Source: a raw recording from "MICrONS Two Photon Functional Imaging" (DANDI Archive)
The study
Excitatory neurons in about a cubic millimetre of one male mouse's visual cortex (75-81 days old), where primary visual cortex meets three higher visual areas, were imaged over several days. The same tissue was later reconstructed by electron microscopy, to relate visual responses to synaptic wiring.

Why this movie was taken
It is one routine excerpt of many, not chosen for what it shows, and may be uneventful. The awake, head-fixed mouse stood on a treadmill with the screen in its left visual field. Single greyscale panel: two-photon GCaMP6 fluorescence in excitatory neurons, brighter as calcium rises with firing. One plane 315 µm deep, field 5 of 6; 1100 x 620 µm, 2.5 µm per pixel. 172 frames over 59.56 s, about 0.35 s apart, each averaging 3 raw frames, so fast changes are blurred. Screen: sports video to 13.7 s (new clip at 3.8 s); rendered 3D scene 13.8-23.8 s; sports videos from 23.9 and 34.0 s; 3D scene 44.0-54.0 s; sports video from 54.0 s. Treadmill speed was near zero; pupil radius varied from 29 to 70 camera pixels (3 s means). Light smoothing, fixed contrast; no motion or bleaching correction. Area borders are unmarked; the picture may be rotated or mirrored.

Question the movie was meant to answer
Which cells or regions change brightness, when, and is there any relation to the screen content or the animal's state?

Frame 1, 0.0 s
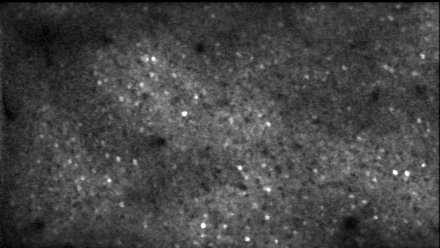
These are excitatory neurons of the visual cortex, probably near the border of layers 2/3 and 4 at this depth, embedded in a neuropil of their own dendrites, axons and synapses. When a neuron fires, voltage-gated channels admit calcium, GCaMP6 binds it and brightens within a fraction of a second, then fades more slowly as calcium is pumped out. Brightness is thus a delayed, smoothed record of spiking. Visual cortical cells are known to respond sparsely and selectively to features in their own receptive fields, with gain set by arousal, which pupil size partly tracks. The movie can test whether cells or whole regions follow the clip changes or the state of this nearly stationary animal.

At the start, with sports video on screen, only a few dozen scattered somata stand out, including a few very bright ones, while most cells barely rise above the neuropil. That fits sparse firing, but one frame cannot separate active cells from cells with high resting calcium or heavy indicator expression. The neuropil glows in broad patches, which may reflect uneven expression or shading by surface vessels as much as activity. The larger dark spots are probably blood vessels cut in cross-section, and many smaller ones unlabelled cell bodies or nuclei that exclude the indicator.

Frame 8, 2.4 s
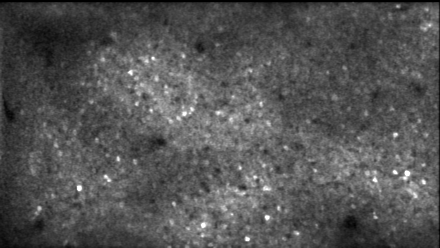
The local network gains activity within a single clip, and different neurons join at different moments, as expected if each responds to its own features in the moving scene. A soma in the lower left flares between 0.7 and 1.4 s and stays bright, as one in the right patch flares too. Meanwhile, the brightest cell of the central patch dims over the interval and another below it fades more gradually, probably as their spiking slows and calcium is cleared.

Beside that dimming central cell, several neighbours brighten and form a short arc by 2.4 s. They may share input, but one episode cannot show that they are connected. A faint straight streak above them could be a dendrite filling with calcium.

Several somata, near the lower edge and at the right, stay bright throughout, which fits either sustained firing or high baseline fluorescence. Neuropil calcium rises by about a quarter in every patch, with the last step between 2.1 and 2.4 s, so shared synaptic input probably increases as well. The pupil is small over these three seconds, which suggests low arousal, and with no clip change yet, nothing here tests a response to clip onset.

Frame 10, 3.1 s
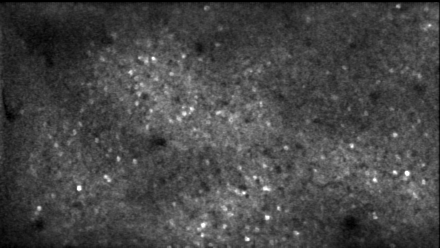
Shared calcium begins to fall before the clip switch, while a few neurons still join. Neuropil loses about a fifth of its brightness between 2.4 and 3.1 s, in every patch together, and the number of bright somata drops with it, as expected if synaptic input and spiking decline across the local network. The pupil is still small on average up to 3 s and widens in the next three seconds, so the fall may mark the start of a change in internal state.

Against that decline, several somata that were faint or invisible at 2.4 s stand out by 3.1 s, including one in the right-centre patch, one near the top edge and one just below the left end of the central arc. A fresh burst of spikes could produce such rapid calcium rises.

The arc persists as its brightest member dims modestly, which fits slow calcium clearance or continued, weaker firing. The streak above it fades, as does a thin process below a right-hand soma; both are probably dendrites losing calcium. The fixed pattern of unlabelled cell bodies is unchanged, so a shift of the focal plane is an unlikely explanation.

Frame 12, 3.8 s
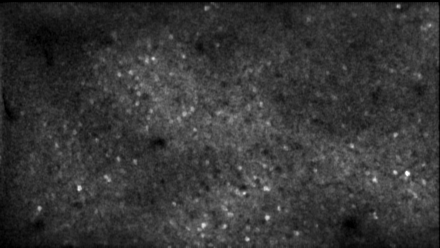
Calcium falls sharply across the local network just before the clip changes. By 3.8 s the neuropil has lost over 40% of its 2.4 s brightness in every patch, and many somata fade with it, including the central arc and the right-centre cell that had flared at 3.1 s. Fewer synaptic inputs and spikes, with calcium being cleared, would produce this. Because the fall starts before the new clip, it cannot be a response to that clip. The pupil widens over the same seconds, from a mean of 29 to 40 camera pixels, so rising arousal, rather than falling, is a candidate; in other mice, dilation of the pupil while the animal is still goes with suppression of slow membrane-potential fluctuations in visual cortex [PMC6331430]. Dark tissue dims in proportion, as expected if part of its light is scattered from bright neuropil; increased blood absorption could add a little, but a change this large is probably mostly neuronal.

The fall is not uniform. A soma in the upper-left patch brightens by 3.8 s while its surroundings dim, most simply a fresh burst of firing. The brightest right-hand cell stays near the display maximum, which may hide a modest decline. Any response to the new clip would appear later.

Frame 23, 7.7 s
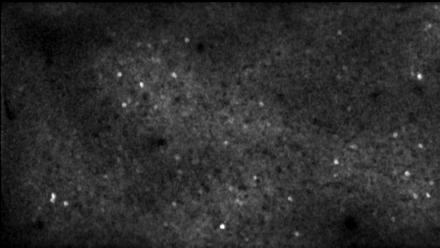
The network becomes sparser over the first four seconds of the new clip: shared calcium keeps falling while a few neurons fire strongly in turn. The neuropil loses a further fifth of its brightness, and the central arc and many somata of the lower central patch fade over seconds, as expected when spiking drops and calcium is cleared. The pupil keeps widening through this interval, to a mean of 48 camera pixels, so falling arousal is an unlikely cause; an aroused, activated state with less shared activity, or weaker visual drive, fits better.

Against that decline, three cells jump together at 4.2-4.5 s, within about 0.7 s of the switch: a central cell, which then decays slowly, a lower-central one that stays bright, and a right-centre cell that climbs further and is brightest from about 5.2 to 6.3 s. These are the best candidates for onset responses in single neurons. Two lower-left sites flare by 6.3 s and a bottom-edge cell by 7.0 s, while upper-left cells brighten one after another. That later staggering better suits selectivity for successive features or spontaneous firing. No region-wide onset response appears.

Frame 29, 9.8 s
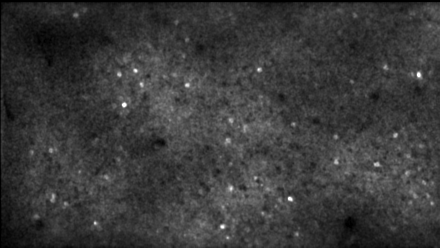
The network reverses its decline: after calcium bottoms out at about 8.0-8.4 s, firing recovers across much of the field with no clip change to trigger it. From 9.1 s, new somata light up in the upper-left, central and lower-left patches and one near the right edge rises sharply. The neuropil starts up in the same frames and is nearly half brighter by 10.1 s, probably from renewed synaptic input and spiking. A salient moment within the clip could recruit such scattered cells together. The pupil is still widening, to a mean of 57 camera pixels, so calcium is no longer moving opposite to it and a rise in arousal also remains possible.

The recovery is selective. One upper-left cell climbs from 9.1 s to become very bright, and two neighbours rise sharply by 9.8 s, as expected from fresh bursts. A lower-central cell jumps at 9.1 s and keeps climbing. Meanwhile the lower-left pair and two other upper-left cells fade, consistent with calcium clearance after their firing slowed. Unlabelled cell bodies keep their pattern, so the rises are most likely neuronal.

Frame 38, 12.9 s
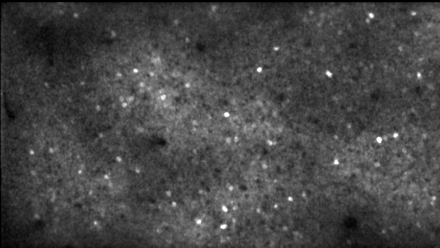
A scattered ensemble is recruited almost together, the clearest shared event so far. Within one or two frames, mostly between 11.5 and 11.8 s, about fifteen somata that had been faint or invisible become bright: two near the top right, others in the right half, and more in the upper-left, central and lower-central patches. Most stay bright to 12.9 s, as expected from bursts followed by continued firing or slow calcium clearance. Because these cells lie hundreds of micrometres apart and the clip has not changed, a cut or sudden motion within it could be driving many receptive fields at once. The pupil is wide and nearly steady, with means of 57 then 59 camera pixels, so no large arousal step accompanies the event, although three-second means would hide a brief one.

The earlier recovery was uneven: neuropil rises by 10.1 s, sags by 11.1 s, then climbs again with the ensemble. Cells active before fade meanwhile, notably the very bright upper-left soma and a lower-right-of-centre one, so activity is also being handed over. A focus shift fits poorly with such bright, sustained signals from cells that hold their positions.

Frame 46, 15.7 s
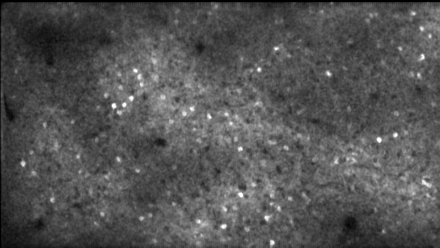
The population exchanges one active ensemble for another around the switch to the rendered scene, but the turnover does not follow the switch cleanly. A small central group, plus one upper-left cell, fires by 13.2 s, before the 13.8 s change, so it probably answers the end of the sports clip or spontaneous input. Another central cell joins by 13.9 s, too close to the switch to assign.

Neuropil then dims through 14.6 s, suggesting less shared input, and jumps by about a third within one frame at 15.3 s in every patch, overshooting its earlier level by 15.7 s. With it, between 15.3 and 15.7 s, new somata light up in an upper-left cluster, near the left and right edges, and in the lower central patch. The earlier ensemble fades, as expected from calcium clearance. A lag of about 1.5 s is long for a simple onset response. The pupil narrows sharply at about this time, from a mean of 59 camera pixels over 12-15 s to 31 over 15-18 s, so a fall in arousal may have raised shared activity; scene features or screen brightness could also contribute.

The bright right-hand pair persists, and tissue landmarks hold their places, so the turnover is neuronal.

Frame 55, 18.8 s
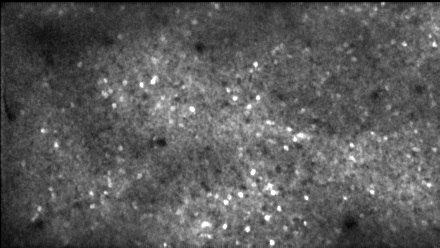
Activity climbs through the rendered scene: a few cells come on and stay active, then a larger ensemble joins them. The upper-left chain that lit up at 15.7 s mostly fades by 16.7 s and the right-hand pair by 17.1 s, consistent with calcium clearance after brief bursts. A site right of centre brightens by 16.0 s, and one in the lower central patch by 16.7 s, and both remain bright to 18.8 s, suggesting continued firing. A soma above the lower central patch jumps by 17.8 s and also holds.

After the neuropil dips at 18.1 s, many cells appear from 18.5 s and more by 18.8 s, in a band through the centre and its right, in the lower central patch and at the lower left. Neuropil recovers with them to the highest level so far, about twice that at 8.4 s, and roughly a hundred somata are active. No clip change occurs here. The pupil is narrow, with means of 31-32 camera pixels, so a rise in arousal is not supported; a salient scene feature or the synchronised activity of a low-arousal state is likelier. Unlabelled cell bodies stay sharp and in place, so the recruitment is not a focus effect.

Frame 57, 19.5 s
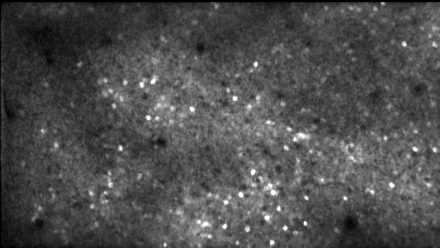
Neuropil calcium recedes after 18.8 s while firing keeps turning over at full strength: neuropil dims across most of the field by 19.2 s and again by 19.5 s, as expected if shared synaptic input drops back and calcium is cleared, yet about a hundred somata remain active. The band right of centre loses some brightness. One central soma falls by about a quarter within one frame, which is within what a decaying GCaMP6 signal can do once spiking stops.

Other neurons take up firing. An upper-left soma and one left of the central vessel rise at 19.2 s and brighten further by 19.5 s. Near the right edge two cells also climb, and another below them jumps from near background by 19.5 s. Much of the lower-central group stays bright, suggesting continued firing or slow clearance. Somata and neuropil therefore part company here, possibly because the neuropil also reports input from outside this plane. The rendered scene continues without a clip change, so successive scene features or internal activity could drive this handover.

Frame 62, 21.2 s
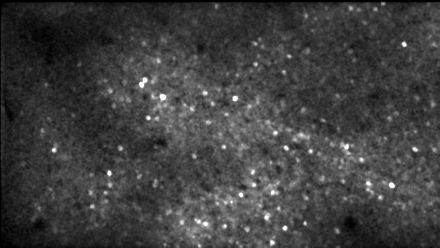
The largest joint recruitment so far happens at 19.9 s, after which the network thins and a small upper-left group outlasts most of it. In that single frame about thirty somata brighten together across the upper-left, right, central and lower-left tissue, bringing the active set to roughly 120, and neuropil brightens briefly too. Such a fast shared rise fits bursts of spikes driven by a common event in the scene or by internal synchrony; the pupil is narrow, which does not favour high arousal.

Two upper-left somata jump from near background to very bright, one beside an already active cell, and both hold to 21.2 s, as continued firing or slow indicator decay would allow. A third cell nearer the centre rises with them but fades, so shared recruitment does not mean equal firing.

Neuropil then dims through 21.2 s, probably as synaptic input declines. Much of the lower-central group fades over about a second, as expected from calcium clearance, yet a cell just below one fading member lights up by 20.5 s. A lower-left soma climbs steadily, while others at the left and right of centre brighten by 20.9 s. This staggering within an unchanged scene suits selectivity for successive features or internal activity.

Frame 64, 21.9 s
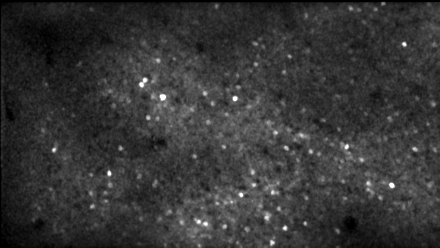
Calcium drains from the population, and no strong new ensemble replaces what is lost. The neuropil dims through 21.6 s and further by 21.9 s in every patch, to about half its 18.8 s level, and many somata fade with it in the lower central group, along the band right of centre and near the right edge. This fall fits weaker synaptic input and spiking while GCaMP6 signals decay. It is not silence: some 77 somata are still active at 21.9 s, down from about 100 at 21.2 s. The rendered scene has not changed. The pupil begins to widen again, from a mean of 32 camera pixels before 21 s to 44 after it, so returning arousal is a candidate cause; a less effective stretch of the scene is another.

A few neurons resist the decline: the upper-left trio, a central soma and single cells at the right stay very bright, suggesting continued firing or slow decay, though display saturation could hide a modest drop. In the lower central patch, one member of a close pair holds or slightly gains brightness while its neighbours fade. Unlabelled cell bodies remain distinct, so loss of focus does not explain the dimming.

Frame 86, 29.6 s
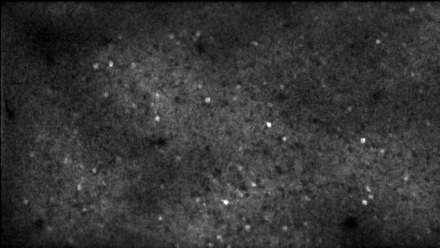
Activity rebounds briefly late in the rendered scene, then drains after it gives way to sports video, before firing passes to a few new cells. Neuropil recovers by about a quarter from 22.6 to 23.7 s as an upper-left soma lights up below the active trio, and by 24.4 s, just after the switch, another upper-left cell and a pair at the bottom edge brighten too.

Calcium then falls nearly everywhere by 25.8 s, and the trio and lower-central group fade, as expected when spiking and synaptic input drop. The active set shrinks from about 75 somata at 23.7 s to 30, and to fewer than 20 by 28.9 s, about as sparse as at 8.4 s. Two lower-central somata outlast their neighbours, fading mainly after 27.2 s. Neuropil makes a short recovery at 27.5-28.2 s. By 28.2 s cells at the upper left, centre and lower right are active; by 29.6 s another lower-central and a right-hand soma join.

The pupil widens steadily, from a mean of 44 to 58 camera pixels, so falling arousal is unlikely; rising arousal or weaker drive from the new clip could explain the fall, and they cannot be separated here.

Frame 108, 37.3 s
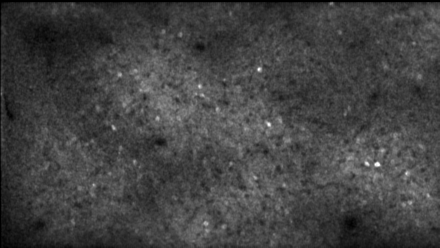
The network drains to its sparsest state so far, then recovers in two stages around the 34.0 s clip change. Calcium falls in neuropil and most somata through 32.0 s, when fewer than ten somata remain active, as expected when synaptic input and spiking drop; a cell left of centre and one in the lower central patch outlast many neighbours. Neuropil turns upward at 32.4 s and has gained about a third by 33.8 s, and a central soma brightens by 33.4 s, so much of the shared recovery precedes the new clip.

Somata are recruited mainly after it. The right-centre soma regains its brightness by 34.1 s, and by 34.8 s about ten others jump, with cells above centre and in the right patch becoming very bright. This somatic step is the best candidate so far for a population clip-onset response, superimposed on a rise already under way.

Neuropil sags by 35.5 s and recovers by 37.3 s, when a neighbour of the bright right-hand cell flares beside it; that cell probably keeps firing. The pupil is very wide and still growing, with means of 64 to 70 camera pixels, so the recovery does not need a fall in arousal.

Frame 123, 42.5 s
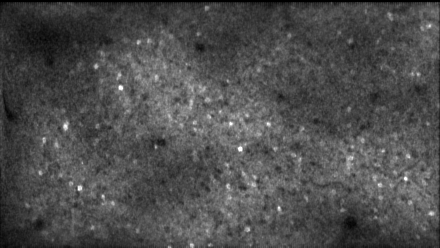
The network recruits two ensembles in turn during one sports clip, separated by a partial lull. By 39.0 s, neurons join the bright right-hand pair to form a local cluster, while a soma at the upper-left patch's edge and one at the lower left jump from near background. Neuropil brightens too, suggesting wider synaptic input. It then dims through 40.8 s and the right-hand pair fades, as expected if firing stops and calcium is cleared. The two new somata stay bright for almost three seconds, more suggestive of continued firing than a single brief burst.

From 42.1 s, neuropil recovers and other cells become very bright at the upper left, left, centre and lower left. The lower-left soma dims as its immediate neighbour flares, so even adjacent neurons fire at different times. This second rise precedes the 44.0 s switch. The pupil, at its widest until 39 s, shrinks from a mean of 63 camera pixels over 39-42 s to 36 over 42-45 s, so falling arousal may contribute, as may clip content. Fine tissue texture differs slightly between 40 and 42 s, so a small depth change could help the faintest cells appear.

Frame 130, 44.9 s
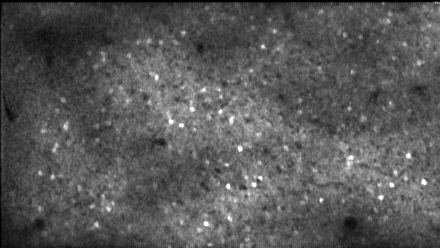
The network recruits more and more cells across the 44.0 s switch to the rendered scene, on a rise that began beforehand. A soma left of centre jumps by 43.2 s. Others in the centre, lower central patch and right patch follow by 43.9 s, presumably driven by the end of the sports clip or internal activity. The earlier upper-left and lower-left somata fade meanwhile, as expected when firing slows and calcium clears.

At 44.2 s, a fraction of a second after the switch, about a dozen somata already rise, in the lower central, central, lower-left and upper-right tissue. Recruitment strengthens at 44.6 and 44.9 s, when nearly twenty sites rise per frame: a central cluster, several in the right patch, and scattered, fainter cells across the previously quiet upper right. This timing makes it a strong onset candidate. Yet the neuropil shows no step at the switch; it had brightened since 42 s and only levels off. The pupil had also become narrow by then, with a mean of 36 camera pixels, so a low-arousal state and early scene features remain alternatives.

A process beside the steadily bright central soma, probably a dendrite, loses contrast by 44.9 s as its calcium is cleared or shared background rises.

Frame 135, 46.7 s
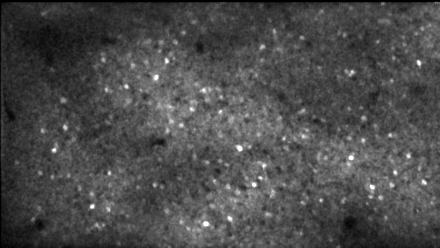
The network moves from the ensemble recruited just after the scene switch to a staggered series of new cells. The central cluster fades gradually from 45.3 s, as do one lower-central soma and several right-patch cells. This is consistent with a transient onset response followed by calcium clearance, though it does not prove one.

Other neurons fire later: an upper-left soma and a lower-left one stand out by 46.0 s, and a right-patch cell flares at 46.3 s near neighbours that are dimming. Near the right edge, an upper cell climbs over the same period. At about 2 s or more after the switch, these better fit successive scene features or internal activity than simple onset drive. Gains and losses nearly balance, so about a hundred somata stay active throughout.

The neuropil stays bright until about 46.0 s and then dims, probably as shared synaptic input declines. A central soma and an upper-left one remain very bright, suggesting continued firing. The central soma appears to lengthen from 45.3 s and stays so to 46.7 s, most simply because a cell touching it has begun to fire. The pupil remains narrow, so these handovers occur without a sign of rising arousal.

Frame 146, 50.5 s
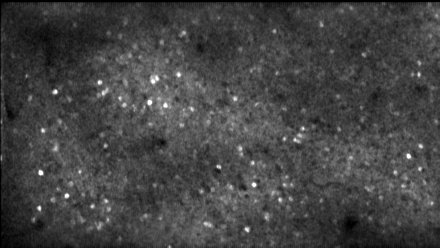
The network recruits one more broad ensemble within the unchanged rendered scene, then shared calcium drains while firing shifts toward the upper-left and lower-left tissue. By 48.8 s, a tight cluster right of centre, a lower-central soma, a bottom-edge cell and an isolated central cell all stand out, and the active set reaches about 120 somata. In the upper-left patch a neighbour flares beside the already bright cell by 48.1 s, and both persist, suggesting continued firing.

Neuropil dims from 49.1 s through 50.5 s, and most of the 48.8 s group fades, as expected when synaptic input drops and calcium is cleared. The long-bright central soma and a bottom-edge one also decline gradually over this interval, probably ending sustained firing. Against this, lower-left cells brighten one after another from 49.8 s, as does another upper-left soma by 50.2 s.

This recruitment comes over four seconds after the switch, so scene features or internal synchrony fit better than onset drive. The pupil averages 35 camera pixels before 48 s and 45 after it, so the ensemble arises as the pupil is narrow or just beginning to widen, and the following decline of neuropil accompanies dilation.

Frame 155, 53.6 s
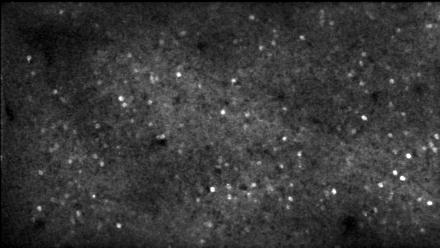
Firing shifts from the upper-left and lower-left tissue to a wide ensemble concentrated in the right patch and lower central patch, all within the rendered scene and before the 54.0 s switch. A right-patch soma jumps by 51.5 s beside the persistently bright one. At 51.9-52.2 s some forty sites rise within two frames, including a group at the right edge, a strong lower-central cell and others at the far left, centre and upper right. Most of the brightest stay so to 53.6 s, suggesting continued firing or slow calcium decay. Their density in the right patch could mean that a scene feature reached receptive fields represented there, though internal synchrony could also recruit it.

Meanwhile the bright upper-left pair, two somata below it and several lower-left cells fade, as expected when spiking slows. Another central cell flares by 52.9 s. Neuropil then dims steeply by 53.6 s and the active set shrinks from about 109 to 78 somata, probably as shared input falls while the pupil continues to widen.

The curved right-patch vessel becomes faint from about 52 s and thin processes sharpen, so a slight depth change may reveal some faint newcomers, but not the bright ones.

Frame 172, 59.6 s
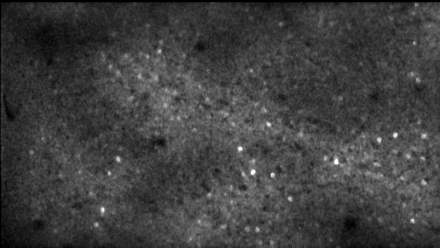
The network lets the right-patch and lower-central ensemble run down across the 54.0 s switch to sports video, then builds a largely different one. Most of its somata fade smoothly to 56.4 s, as expected when spiking slows and calcium is cleared. Since neuropil was already dimming at 53.6 s, the switch did not start this fall. Activity also became sparse after the 23.9 s switch from rendered scene to sports, but the pupil was widening both times, so two cases cannot separate clip from arousal.

Recovery is staggered. A lower-central soma emerges by 55.7 s and becomes very bright by 57.5 s with two neighbours, while neuropil brightens along the centre and right patch. A right-patch cell, pyramid-shaped with a short process that is probably a dendrite, follows by 58.2 s, as does a lower-left soma. At seconds after the switch, successive clip features fit better than onset drive, and the pupil, now wide at 57-60 camera pixels, shows no large change to explain it.

Overall, individual neurons exchange activity continually, and clip switches are not consistently followed by shared responses. Across the minute, shared calcium tends to be high when the pupil is narrow and low as it widens, a link to arousal that the screen does not explain by itself.

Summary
Excitatory cortical neurons admit calcium when they fire, and GCaMP6 reports it as fast brightening and slower decay. Neuropil carries the summed calcium of many dendrites and axons. Over this minute, scattered ensembles replaced one another within seconds, while neuropil calcium rose and fell together in all patches over a 2.4-fold range. Neuropil fell by over 40% from 2.4 to 3.8 s, sank to 8.0-8.4 s and recovered by 10.1 s; a shared burst came at 11.8 s. A sharp rise at 15.3 s opened the most active period, with neuropil peaking at 18.8 s and about thirty somata recruited in one frame at 19.9 s. The network became sparse by 25.8-28.9 s and sparsest at 32-33 s, then recruited cells by 34.8, 39.0 and 42.5 s. Recruitment grew across the 44.0 s switch, recurred at 48.4-48.8 s, and a wide ensemble denser in the right patch came on at 51.9-52.2 s. That group ran down to 56.4 s before a different set built up. Tissue stayed registered to within about half a micrometre, so most changes are neuronal; slight depth changes near 41 and 52 s make only faint appearances less secure.

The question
Which cells change, and when, is clear for bright somata: the frames at 0.0, 9.8, 21.2, 42.5 and 59.6 s share few active cells. All patches rise and fall together in neuropil, including the dimmer upper right.

There is a relation to the animal's state. Neuropil is bright when the pupil is narrow (0-3, 15-21, 42-48 s) and declines as it widens (r = -0.62 over the 3-s means, -0.72 against the pupil one bin later). It is not one-to-one: neuropil also recovered with a wide pupil at 9-13 and 37-39 s. The same inverse relation, strongest with the pupil lagging, appears in three other recordings from this mouse with different screens, including drifting stripes; in a fourth, with a steadily small pupil, neuropil still fluctuated. Only about two cycles occur here, so this is correlation. In other mice, pupil dilation at rest accompanies noradrenergic and cholinergic activity [PMC5105162] and smaller slow membrane-potential fluctuations in visual cortex [PMC6331430], a plausible mechanism. Blood absorption can dim fluorescence, but by about 1% at running onset in one GFP study [PMC12119086], so it probably explains little of this swing. The treadmill was still, so locomotion is untested.

The relation to the screen is weaker. More somata were active in both rendered scenes (about 85-90 of 500 tracked sites) than in the complete sports clips (23-36), but the pupil was also narrower then. In another recording a sports clip with a narrow pupil matched the rendered scenes, and a rendered scene with a wider pupil was sparse. The two scenes here also recruited different cells. Switch responses are inconsistent: three cells jumped just after 3.8 s and about ten by 34.8 s, and recruitment strengthened at 44.2-44.9 s, but the last two rode on rises already under way. The largest joint recruitments, at 11.8, 19.9, 48.4 and 52.2 s, came within clips.

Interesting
1. Some neurons seem to rejoin later ensembles. Three right-patch somata and one lower-central soma bright at 9.8 s are bright again at 59.6 s: four of about 17 active sites, where chance predicts fewer than one. Both moments have sports video and a wide pupil, so they could share feature preferences, connections or a preferred state, or simply be often active. Registered traces, shuffled coactivity tests and repeated clips would test this, followed by their wiring in the electron microscopy.

2. Adjacent neurons can be coupled or independent. An upper-left pair is bright together at 21.2 s, whereas a lower-left soma dims as its neighbour flares by 42.5 s. This could reflect mixed tuning at cell scale. I am fairly sure of the timing, but overlapping signals could mislead. Pairwise correlations after neuropil correction would help.

3. Neuropil and bright somata dissociate. During the 34.0-43.9 s sports clip neuropil averages nearly as bright as in the rendered scenes, yet fewer than half as many somata are active; at 42.5 s neuropil exceeds its 21.2 s level with about two-thirds as many. Synaptic input or out-of-plane firing could dominate. I am moderately confident. Volumetric imaging with a calcium-independent marker would test it.

